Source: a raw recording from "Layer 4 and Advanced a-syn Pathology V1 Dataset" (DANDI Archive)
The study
Alpha-synuclein preformed fibrils, which seed Lewy-like aggregates, were injected into mouse primary visual cortex (V1), and neuronal calcium was then imaged there in living mice: layer 4 at 3-6 months after injection, and another line at 11-13 months.

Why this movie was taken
It is one of many recordings collected to follow V1 activity, and was not chosen for what it shows. It is a visual stimulation run (labelled DG, read as drifting gratings) in Scnn1a-Cre:GCaMP8s mouse 1271 at 3 months; whether this mouse got fibrils or was a control is not stated. Stimulus times are not stored. Two-photon imaging of GCaMP8s, mainly in layer 4 excitatory neurons; it brightens when they fire and does not label aggregates. Left: fluorescence, fixed contrast. Right: same field, rise above each pixel's 30th percentile in the clip (dF/F), black 0% to white +51%; fine speckle is noise, embossed edges are tissue motion. The clip is an excerpt (raw frames 711-1310 of 1500) of 59.6 s in 150 frames, four raw frames averaged into each (about 0.4 s), so faster changes are blurred. Frames were rigidly aligned, downsized and smoothed; bleaching is uncorrected. Spatial scale unknown; orientation may be rotated or mirrored.

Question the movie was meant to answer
Does fluorescence in this field change during the run, and if so where, when and how strongly?

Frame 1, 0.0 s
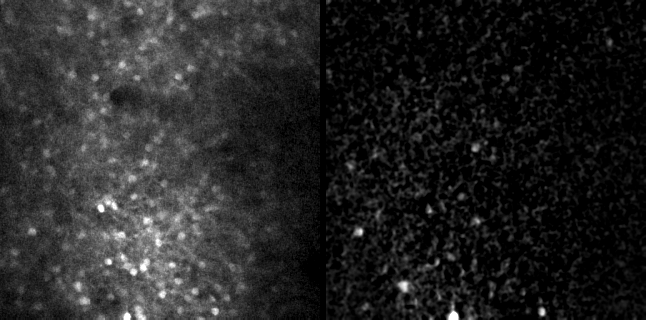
The imaged tissue is mouse V1, where layer 4 excitatory neurons receive visual input from the thalamus, exchange signals with neighbouring layer 4 cells and pass activity mainly to layer 2/3. When a neuron fires, calcium enters through voltage-gated channels, and GCaMP8s brightens within milliseconds to tens of milliseconds, then fades over a few hundred milliseconds or more as calcium is cleared. In other work, each drifting grating drives only the subset of neurons tuned to it. The run can show which cells respond and how strongly; alpha-synuclein seeds might alter this, but this mouse's treatment is unknown.

Many small, round somata sit in a diffuse haze, probably neuropil plus out-of-focus cells. Somata are brightest and densest in one part of the field; the dim flank probably lies under a surface vessel or has weaker expression, and the small dark hole may be a vessel.

Activity is sparse now. One soma at the field edge reaches the top of the dF/F scale, a few others are clearly raised, and most stay near baseline, so only these few probably fired recently. A tight cluster of bright somata shows little dF/F, so its brightness more likely reflects indicator level or steady calcium than a new burst. No population-wide response is evident, and stimulus state is unknown.

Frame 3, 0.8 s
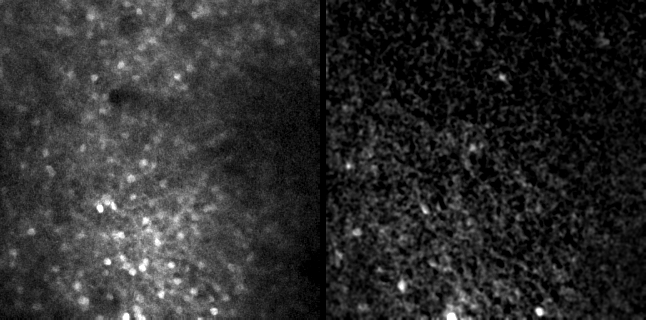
Firing stays sparse, and the active set is shifting slightly rather than being recruited together. The saturated soma at the field edge and two neighbours in the same dense region keep raised calcium throughout. Because GCaMP8s decays over hundreds of milliseconds, this probably means either continued spiking or incomplete clearance after a burst; clipping hides any change in the brightest cell. One soma on the sparser side flank dims early and stays lower, consistent with calcium being cleared after firing. A small soma beyond the dark hole becomes distinctly brighter by the end, probably from new spikes, though one time point is weak evidence.

The haze also rises by about 5% over the dense region and both flanks, but by only 1-2% beyond the hole. Weak shared activity in layer 4 dendrites and axons would explain so uneven a rise. The tissue makes one small sideways jump, but most of the rise comes after it and cell outlines stay sharp, so a change in focal depth is the less likely cause. The elongated signal beside the bright cluster is more likely motion than firing.

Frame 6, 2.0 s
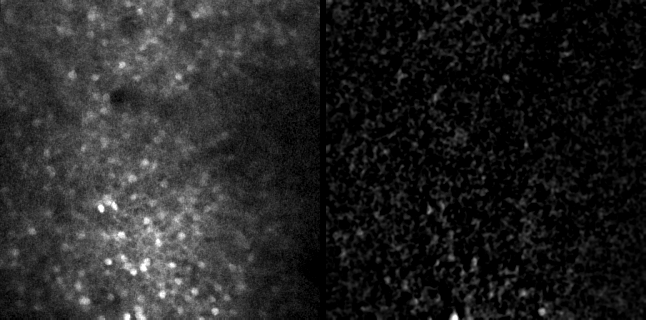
The few active layer 4 neurons are falling quiet, at different speeds, and calcium clearance now outweighs new spiking. Of two somata beside the saturated edge cell, one falls from the top of the scale to near baseline between 0.8 and 2.0 s, while the other declines more slowly and still holds about 30% dF/F at 2.0 s. Several cells on the sparser flank also fade. This graded decline fits pumps and exchangers removing calcium after a burst, with GCaMP8s unbinding alongside; extra spikes could have prolonged it in the slower cell. No comparably strong new soma appears.

The edge cell still reaches the top of the scale, so it probably keeps firing or began with more calcium. Its bright area shrinks, but motion at the border could contribute. The soma beyond the dark hole is already dim by 1.2 s, so its rise was brief and remains weak evidence of spiking.

The diffuse rise also subsides where it had been strongest, by 7-8% over the dense region and sparser flank but by less than 1% beyond the hole. This regional pattern fits neuropil calcium falling back better than a change of focus, although the tissue makes another small sideways jump at 2.0 s.

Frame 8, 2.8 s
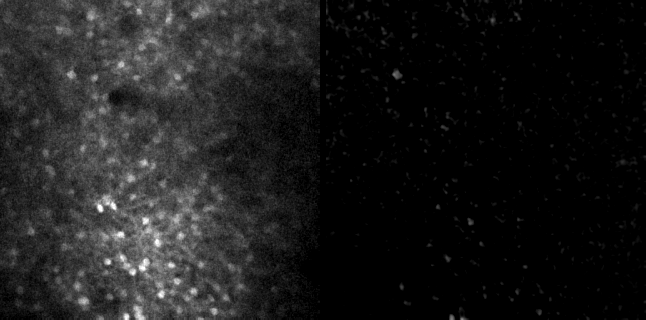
The whole field loses calcium signal together between 2.0 and 2.4 s, most likely because layer 4 and its neuropil fall quiet as a shared drive ends. Haze falls by about 9-11% everywhere, dim flank included, and most tissue stays at or below its 30th-percentile level at 2.8 s. The tissue jumps sideways slightly in the same step, but an equal jump accompanied rising haze at 0.4 s, and cell structure is unchanged. Bright somata that were not firing lose slightly less than the haze around them, which a loss of focus or of excitation light would not predict. In layer 2/3 of V1, neuropil responses to moving gratings are likewise more reliable than those of neighbouring somata, and its stimulus-independent fluctuations are coherent across at least 200 µm [PMC5519560].

The edge cell finally leaves the top of the scale by 2.4 s and is only modestly raised at 2.8 s, so its calcium is probably clearing, though border motion may contribute. Against the fall, one soma beyond the hole, toward the sparser side, rises distinctly at 2.8 s. This local gain suggests new spikes in that cell, but needs to persist.

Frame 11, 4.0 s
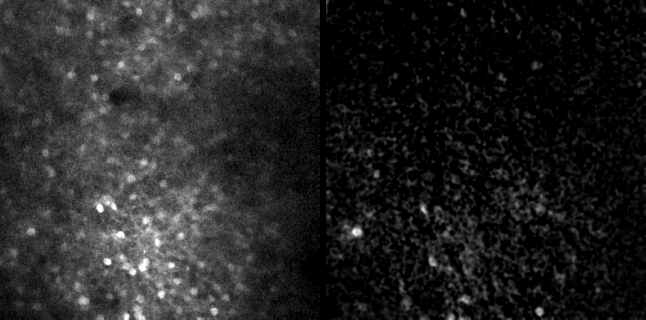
Layer 4 stays quiet until 3.6 s, when the haze begins to recover, and by 4.0 s a few neurons have joined the surrounding neuropil. The dF/F is lowest around 3.2 s. The soma beyond the hole fades by then and is near baseline by 3.6 s, so its rise was brief and remains weak evidence of spiking.

At 4.0 s a soma on the sparser flank jumps from baseline to near the top of the scale and also brightens in fluorescence, which most likely reports a spike burst. Smaller rises appear in a soma within the dense region and another near the field edge. The elongated signal at the bright cluster is more likely motion.

The haze rises almost evenly at 3.6 s and then mainly over the dense region and sparser flank, by about 11%, while the area beyond the hole gains only about 2%. The tissue does not shift measurably during that second step, so this uneven pattern suggests shared input and dendritic or axonal activity rather than focus. A grating onset could provide it, though stimulus timing is unknown.

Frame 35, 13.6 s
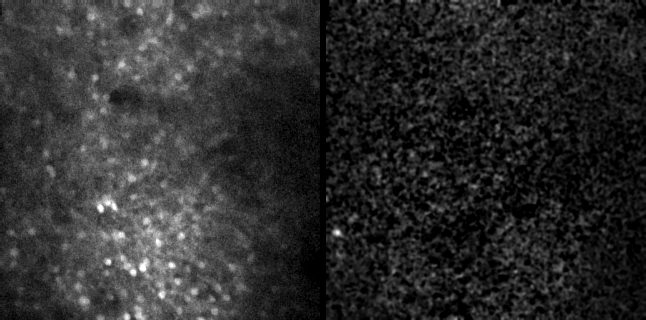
Layer 4 passes through a second active period around 7.2-9.2 s, then falls quiet and recovers. The neuron that burst on the sparser flank at 4.0 s peaks near 4.8 s, falls by 6.4 s, rises again at 7.2-8.0 s and clears by 10.4 s, so it probably fired in at least two bouts. The first field-edge cell saturates at 4.8 s and again from 7.2 to 9.6 s, fading by 10.8 s. At 7.6-8.8 s several somata in the dense region, on the sparser flank and beyond the hole are raised with it, which suggests shared drive. Later, a sparser-flank soma climbs from about 11.6 s, peaks near 12.8 s and fades by 13.6 s; this mostly rising, local transient is good evidence of spiking. A further soma at the flank border is now at the top of the scale, probably from new spikes, though a single strong time point beside the border is weak evidence.

The haze has now collapsed three times at roughly 4 s spacing: 2.4-3.2, 6.4 and 10.4-11.2 s. This regularity fits a repeated stimulus, perhaps a grating cycle, better than drift. After the last trough the haze around silent somata rises about 12% by 13.6 s while the somata themselves gain about 7%, favouring neuropil activity. The tissue has begun to jitter, softening the cells, so motion may add to the latest rise.

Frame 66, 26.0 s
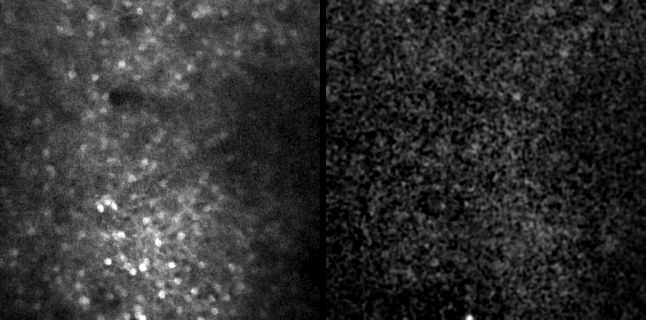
Layer 4 becomes much more active in the middle of this interval, from about 16 to 22 s, and one neuron is still firing now. Two adjacent somata at the sparser flank's border climb together by 18.4 s; one stays clipped until 20.8 s, and both clear by 23.2 s. A cell beyond the dim flank rises first at 16.4-17.2 s, then exceeds the scale from 18.8 to 22.0 s, and a second field-edge soma does so from 19.2 to 20.4 s. Such long plateaus need repeated spiking, since calcium from one burst would clear sooner. The flank-border soma seen at 13.6 s fades over about two seconds.

The second field-edge soma rises again from 23.6 s and is still at the top of the scale at 26.0 s. At 24.8 s several scattered somata, including the cell beyond the dim flank, flash with it and mostly fade by 25.6 s, hinting at brief shared drive.

The haze stays high from 16.4 to 22.0 s with only a shallow dip at 18.4 s, then collapses by 23.2 s and recovers by 24.8 s. At that collapse silent somata lose about 8% and the haze around them about 14%, favouring a fall in neuropil calcium. The tissue jitters until about 23 s, so embossed edges in this period are motion, and the animal may have been moving.

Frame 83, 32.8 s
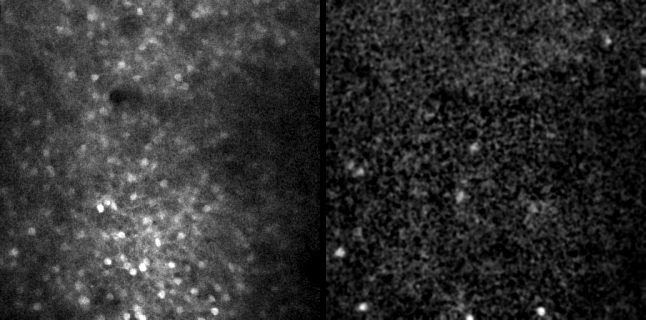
Scattered layer 4 neurons now show two bouts of near-simultaneous activity, with several of the same cells taking part. At 28.4-28.8 s, somata on the sparser flank, in the dense region and at its field edge are raised together; three field-edge cells saturate. Most of the scattered somata fade by 29.6 s as calcium clears, and several rise again from 32.0 s. The clearest repeats are a soma at the outer corner of the sparser flank and a field-edge cell at the dense region's far side, which stays raised between the bouts. A soma between the hole and the dense region peaks at 28.8 s, rises again at 30.4 s and once more from 32.0 s. One of the two flank-border neighbours active around 19 s also fires again, saturating at 32.4 s.

This supports the earlier hint of shared drive. The second field-edge soma stays strongly raised until 30.4 s, falls to about 20% by 31.2-31.6 s and is back at the top of the scale at 32.8 s.

The haze dips at 26.4-26.8 s and collapses at 30.8-31.2 s, again about 4 s apart, while the tissue stays almost still. Focus is therefore a poor explanation, and a repeated visual drive fits better. Haze alone cannot explain the second bout: at 29.6 s it was at least as strong, yet these somata were dimmer.

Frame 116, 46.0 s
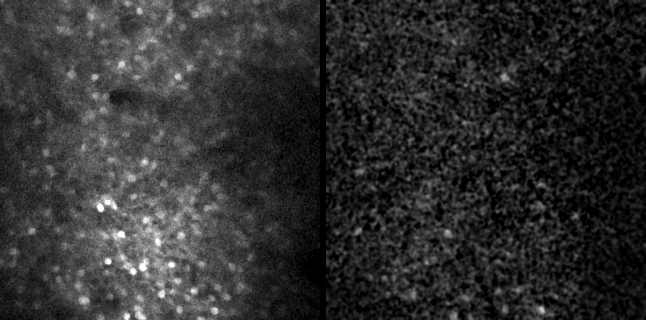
Several layer 4 neurons have just taken part in another near-simultaneous bout, and calcium clearance now dominates. Earlier in the interval the cell beyond the dim flank saturates again from 35.2 to 36.4 s, while a flank-border soma stays raised from 32.8 to 38.0 s and another sparser-flank soma fires at 35.2-36.4 s. One soma beyond the hole flashes at 40.8-41.6 s.

The broad bout begins at 44.4 s and peaks at 44.8-45.2 s, in the dense region, on the sparser flank, beyond the hole and at the field edge. Two field-edge cells, a dense-region soma and the beyond-hole soma reach the top of the scale. By 46.0 s most have faded, leaving graded residues in these cells, which suggests a finished burst. A pair of sparser-flank somata and a field-edge cell were also raised at 32.8 s, supporting recurring shared drive, although the membership differs between bouts.

The haze peaks with the somata at 44.8 s. It had fallen at 34.4-34.8, 38.8, 40.4 and 42.8-43.6 s, so apart from one extra dip the roughly 4 s spacing continues. The tissue is nearly still after 43.2 s, so the bout and its neuropil rise are unlikely to be motion. Nor does haze create the bout: at 44.0 s it was already at least as strong as now, yet most of these somata barely stood out.

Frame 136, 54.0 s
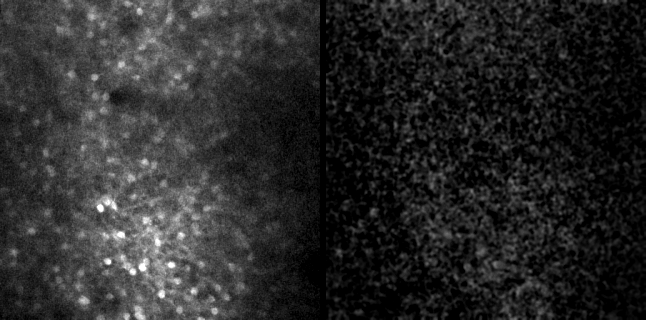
Layer 4 is nearly quiet at 54.0 s: the somata that still held calcium at 46.0 s are back near baseline, and no cell stands out clearly. The haze is weak, and faint rims in the dense region look more like noise or tissue motion than firing.

A few cells were active separately before this. The field-edge cell at the dense region's far side stays raised after 46.0 s, returns to the top of the scale at 48.0-49.2 s and rises again at 52.4-52.8 s before fading by 53.6 s, so it probably kept firing in repeated bouts. A soma beside the hole shows a ring-like rise at 49.2-50.0 s, peaking at 49.6 s and gone by 50.4 s; three time points suggest a short spike burst. The dense-region soma with residual calcium at 46.0 s brightens modestly at 52.0 s and then weakens, while a second dense-region soma stays modestly raised from 52.0 to 53.6 s. These staggered, local changes suggest brief firing followed by calcium clearance, without a broad bout like that around 45 s.

The haze falls at 46.8 and 50.4-51.2 s, about 4 s apart, and recovers each time while the tissue stays almost still. At both falls silent somata lose less than their surroundings, which favours rhythmic neuropil activity over a focal shift.

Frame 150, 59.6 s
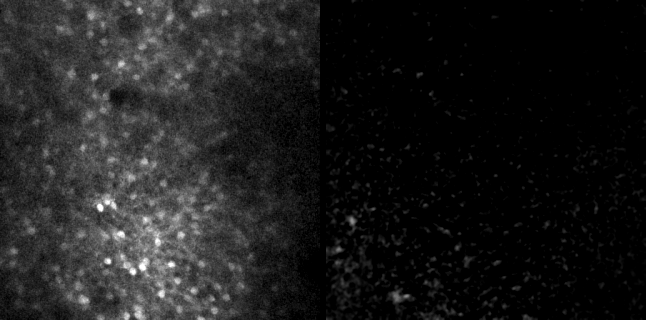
Layer 4 firing stays sparse to the end, now mainly on the sparser flank. Two adjacent border somata there, the same pair that fired around 19 s, rise from about 56.0 s, are strongly raised by 56.8 s and fade to a faint residue by 58.4-58.8 s, as expected for a short bout of spiking followed by calcium clearance. Another flank soma emerges around 58.0 s and persists, and a cell near the field edge, between the flank and the dense region, gains from 56.8 s and still holds about 22% at 59.6 s. Because both stand out while almost everything else dims, they probably fired. The elongated flash at the bright cluster, strongest at 57.2 s, is more likely motion.

The haze climbs field-wide until 57.6 s and collapses by 58.4 s, in time with the roughly 4 s rhythm. Silent somata lose about 12% while the haze around them loses about 16%, so falling neuropil calcium probably leads, although the tissue jitters strongly here and motion may add to it. Overall, the clip supports local activity, occasional shared bouts and a rhythmic population signal that is probably visually driven; grating tuning and any alpha-synuclein effect remain untested.

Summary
Layer 4 excitatory neurons in V1 receive visual input from the thalamus and pass activity mainly to layer 2/3. Spikes admit calcium, GCaMP8s brightens, and clearance dims it over about a second here. Throughout the minute, somatic firing was sparse and moved between cells, on top of a field-wide neuropil rhythm of about 4 s. A few somata were active at 0 s and most had faded by 2.8 s; a sparser-flank soma burst at 4.0-4.8 s and again at 7.2-8.0 s, and another peaked near 12.8 s. From about 16 to 22 s the haze stayed high and several cells fired for seconds, including two flank-border neighbours. The kymograph follows a cell beyond the dim flank, weakly active early, strongly active from about 19 to 22.5 s and again from 35 to 37.5 s, then nearly silent.

Several scattered neurons rose together near 8, 24.8, 28.8, 32.8 and 45 s, suggesting shared drive. Later activity was mostly local: field-edge and dense-region cells at 48-53.6 s, then the flank-border pair at 56.8 s. The haze fell field-wide every 4 s or so, which most likely reflects neuropil calcium falling between stimuli rather than focal motion.

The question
Yes. Fluorescence changes both in individual somata and across the whole field. Many somatic transients reach tens of percent dF/F, and the strongest exceed the 51% ceiling, so their true size is hidden. The first field-edge cell at 0.0-2.0 and 7.2-9.6 s, the flank-border pair around 19 s and the kymograph cell at about 19-22 s are the strongest examples; the first two lie near borders. The shared bout peaking at 44.8-45.2 s leaves graded residues at 46.0 s. Field-wide signal swings by about 10% from peak to trough on average, with a period of 4.0 s that carries about half of its fluctuation after slow drift is removed. Stimulus locking is likely, but without stimulus times or treatment, neither grating tuning nor alpha-synuclein effects can be judged.

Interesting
1. The population follows a 4.0 s clock, probably the grating cycle. Three recordings from other mice and another from this mouse peak at 3.9-4.1 s, clearly in some and weakly in others; a later recording from this mouse shows almost no rhythm. Counted from the start of each run, phases agree across all six (mean vector length 0.92, about p = 0.006). Somata above their local haze also become active more often at one phase of the cycle. Confidence is high for the rhythm and moderate to high for a visual cause. Test it with stimulus logs and blank trials.

2. The rhythmic haze behaves like neuropil calcium. It rises in proportion to local brightness, so it is not stray light added evenly; silent bright somata change less than their surroundings (12% against 18% between low and high frames), and cell structure is equally sharp at peaks and troughs. Focus or laser power would not predict this, though blood volume could add to it. Confidence is moderate to high. Test it with a calcium-insensitive red marker.

3. Activity may change with movement. The tissue jitters at about 12-23, 33-43 and 55-60 s, when the kymograph cell and flank-border pair were often active, while other cells were more active in still periods. Of 62 somata, 17 followed jitter by a shuffle test, where about three would be expected. Motion artefacts could contribute, and the kymograph cell might instead prefer certain gratings. Confidence is low. Test it with running and pupil records.

